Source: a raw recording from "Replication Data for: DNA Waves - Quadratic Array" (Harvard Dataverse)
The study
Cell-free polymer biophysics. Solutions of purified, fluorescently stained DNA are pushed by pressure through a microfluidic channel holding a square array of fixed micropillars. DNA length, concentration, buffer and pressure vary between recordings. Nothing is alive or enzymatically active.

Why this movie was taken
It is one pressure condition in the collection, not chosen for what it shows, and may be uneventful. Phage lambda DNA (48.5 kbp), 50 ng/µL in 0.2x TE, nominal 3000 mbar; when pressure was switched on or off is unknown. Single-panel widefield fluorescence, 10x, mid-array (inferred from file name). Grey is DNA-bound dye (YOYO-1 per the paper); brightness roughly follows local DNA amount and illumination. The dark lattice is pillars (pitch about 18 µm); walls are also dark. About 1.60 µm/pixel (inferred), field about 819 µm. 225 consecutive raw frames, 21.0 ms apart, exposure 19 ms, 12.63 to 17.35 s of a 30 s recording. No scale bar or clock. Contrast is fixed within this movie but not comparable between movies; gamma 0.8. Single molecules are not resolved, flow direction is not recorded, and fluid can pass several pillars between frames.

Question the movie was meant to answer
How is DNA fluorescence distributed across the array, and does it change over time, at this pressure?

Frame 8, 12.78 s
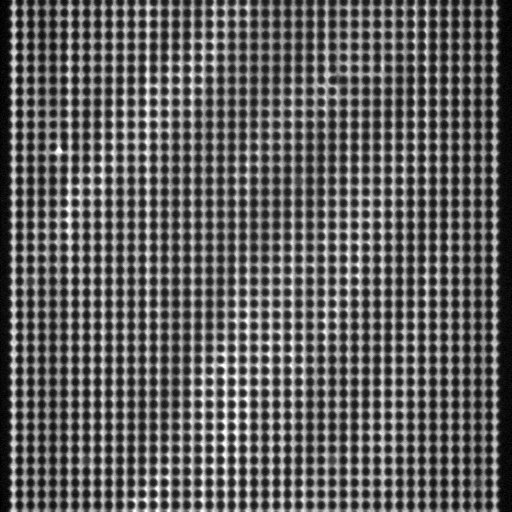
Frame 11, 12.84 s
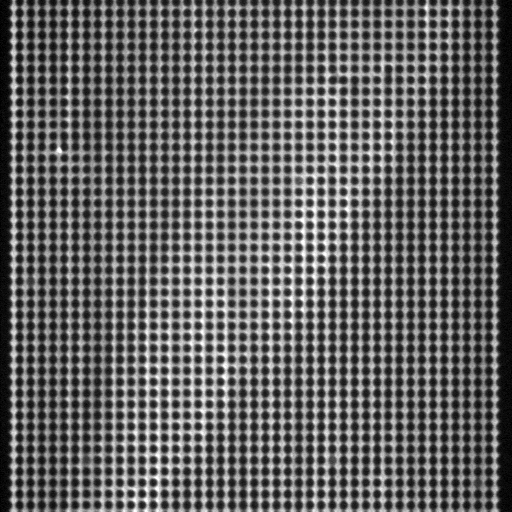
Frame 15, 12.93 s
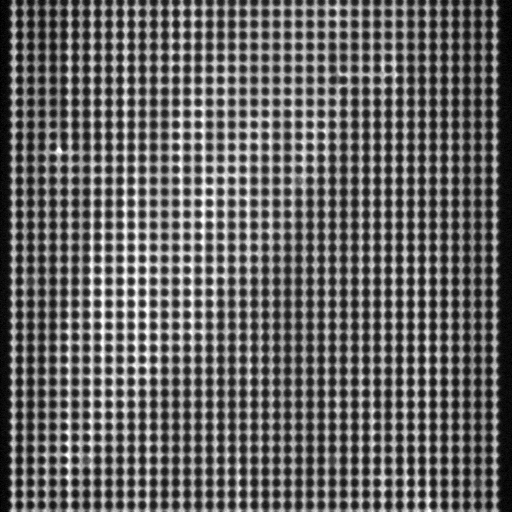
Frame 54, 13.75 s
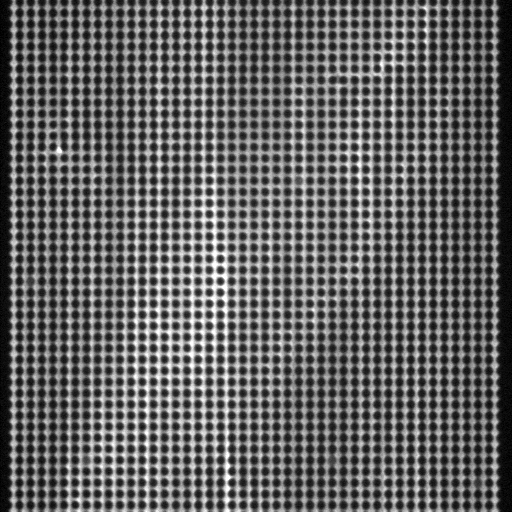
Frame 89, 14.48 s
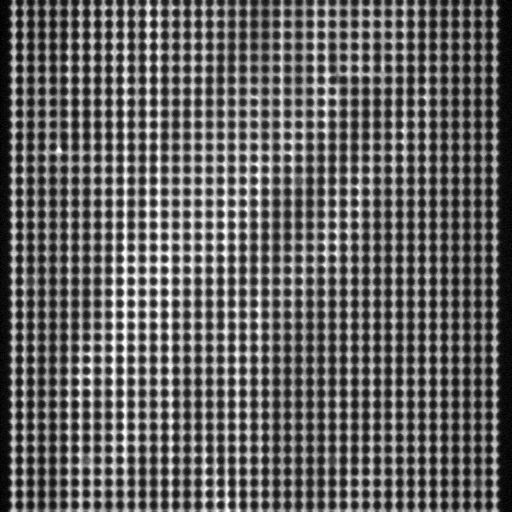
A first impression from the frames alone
Filling front is fast and diffuse while the emptying rear is slow and sharp, although one pore fills and empties equally fast. Seen: fronts advance about four to six rows per frame and rears about three to four, so zones widen as they mature (frames 8 to 15, 45 to 58, 186 to 193). Individual pores switch either way within one or two frames. In the kymograph, emptying edges are slanted while many filling edges look nearly simultaneous along the sampled pillars. Inference: the asymmetry lies in how switching spreads between pores, as in an excitable or bistable medium with different forward and backward transitions, rather than in slow loading and fast release within a pore.

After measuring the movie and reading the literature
DNA wave fronts slightly outrun their rears
When a concentrated DNA solution is forced through a pillar array, bright diagonal bands sweep across it, and their brightening edge climbs the image about 7 to 16% faster than their dimming edge at the highest pressure, a small difference that depends on place and partly on brightness changes shared by the whole field.

First, what counts against the finding. When brightness changes shared by the whole frame are subtracted, the front's excess speed at 3000 mbar falls from 16% to 7%, and along the edge's own normal from 16% to 4%. Two of two other movies show no certain excess along the normal. Front and rear widths differ by about 3% in this movie, and the front is wider in only 3 of 5 time blocks.

DNA solution pushed hard through this pillar array gathers into bright oblique bands that move from lower right to upper left, about one every 14 frames (0.3 s). The first reader proposed a fast, blurred filling front and a slow, sharp emptying rear, with any one pore filling and emptying alike.

What is seen: with arrival times linked pore by pore at matched thresholds, filling spreads at about 5.1 rows per frame and emptying at 4.3. Spatial crossings agree in sign at 6 of 6 brightness levels. The excess is positive in 5 of 5 time blocks, or 4 of 5 after frame-mean subtraction. Surrogates give none, and synthetic waves return the right sign, somewhat compressed. It is clearest at lower left, where 3 of 3 movies show it raw and 2 of 3 exclude no difference after subtraction; it is undetectable at upper left here. A pore rises in 1.85 and falls in 1.94 frames, near the sampling limit, with no slow loading beforehand. Steady widening is not general: 1 of 3 named intervals grows throughout.

What is inferred: at lower left the leading edge is steeper than the trailing edge in 3 of 3 movies. Such tilt alone makes the front climb faster along a column at equal normal speeds, as a synthetic wave shows. I therefore favour a mostly geometric account: bounded zones grow, merge with new patches and fade, with field-wide brightness adding to the effect at 3000 mbar. A wave speed that depends on brightness level is possible, since the bright part of the front moves more slowly. Different trigger rules for filling and emptying are not excluded, but that residue rests on one movie and one processing choice. No mechanism was tested, and whether a pore has two states was not tested either.

The nearest paper opened, PMC10893274, describes these waves, their switching and the build-up and shedding of DNA around pillars; only the front-rear comparison is left as new. The source paper could not be opened. Millisecond exposures and repeats at several positions would decide.

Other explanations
(A) Bistable or excitable pores with different forward and backward transition speeds (about 10%). For: raw normal ratio 1.16 at 3000 mbar; similar pore rise and fall; no slow pre-rise. Against: normal ratio about 1 in 2 of 2 other movies; 1.04 after frame-mean subtraction; no excess at upper left; bright episodes do not lengthen along the path. Two-state behaviour of a pore was not tested.
(B) Concentration-dependent wave speed, front spreading and rear steepening (about 15%). For: front speed falls with brightness level, 3.74 to 3.31 rows/frame from 30 to 80%, rear only 3.28 to 3.08; wider front on average in 3 of 3 movies; spatial gradient skewness -0.12, surrogate sd 0.03. Against: width difference about 3% at 3000 mbar; at 2000 mbar level dependence similar on both edges (2.09 to 1.97 and 2.09 to 1.99).
(C) Field-wide brightness or column-long fast advection alone makes filling look simultaneous (about 10%). For: subtraction removes half or more of the 3000 mbar excess; near-simultaneous links commoner for filling (0.21 vs 0.16). Against: vertical ratio stays 1.07 [1.04, 1.10]; in the lower left these links are equally common (0.09 vs 0.10); 2000 and 1500 mbar lower-left values barely change.
(D) Threshold, gamma, saturation or bleaching artefact: unlikely; levels swept, surrogates zero.

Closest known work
Nearest: PMC10893274 (opened, passages only): same group and kind of DNA solution. Same: device-scale waves in quadratic arrays, kymographs (Fig 2 caption), left/right flow switching, periodic build-up and shedding of DNA in vortices between pillars. Left as new: only the separate measurement of filling and emptying edges. PMC10603618 (opened, passages): waves with triangular pillars; Fig 4 gives intensity around a pillar in time as wavefronts pass, about 1 Hz for flatwise flow; no front/rear comparison in the passages read. PMC9611613 (opened, passages): wave peaks in DNA sorting arrays, nothing on edge asymmetry. PMC6368571 (abstract only, not opened): elastic waves between two obstacles; no array.

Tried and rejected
Derivative cross-correlation as main evidence: gave 4.41 vs 3.80 rows/frame but badly overestimated speeds of synthetic waves. First synthetic control used residuals that still held wave signal; redone with shuffled noise. Brightness-gradient weighting gives only 3.00 vs 2.94 rows/frame at one-frame lag, CI touching zero, and at 2000 mbar a slightly slower front (1.71 vs 1.75). Temporal skewness 0.05, surrogate sd 0.03: uninformative. Normal ratio at 3000 mbar depends on link window: 1.18, 1.16, 1.09 for windows of 3, 4, 6 frames; at 2000 mbar 1.11, 1.06, 1.09; at 1500 mbar 1.01, 0.94, 0.91. Medians give 1.20, 1.11, 0.97. An intrinsic normal-speed excess and its pressure trend are therefore not claimed as shown.
Could processing produce it? Cell averaging, smoothing, thresholding and linking do not in synthetic or surrogate data. The 19 ms exposure blurs both edges over several rows, so true sharpness is untestable; 225-frame excerpts at one position limit the sample; widefield projection through depth is untested. Missing tests: millisecond exposure, several positions, repeated recordings per pressure, a direct two-state test.

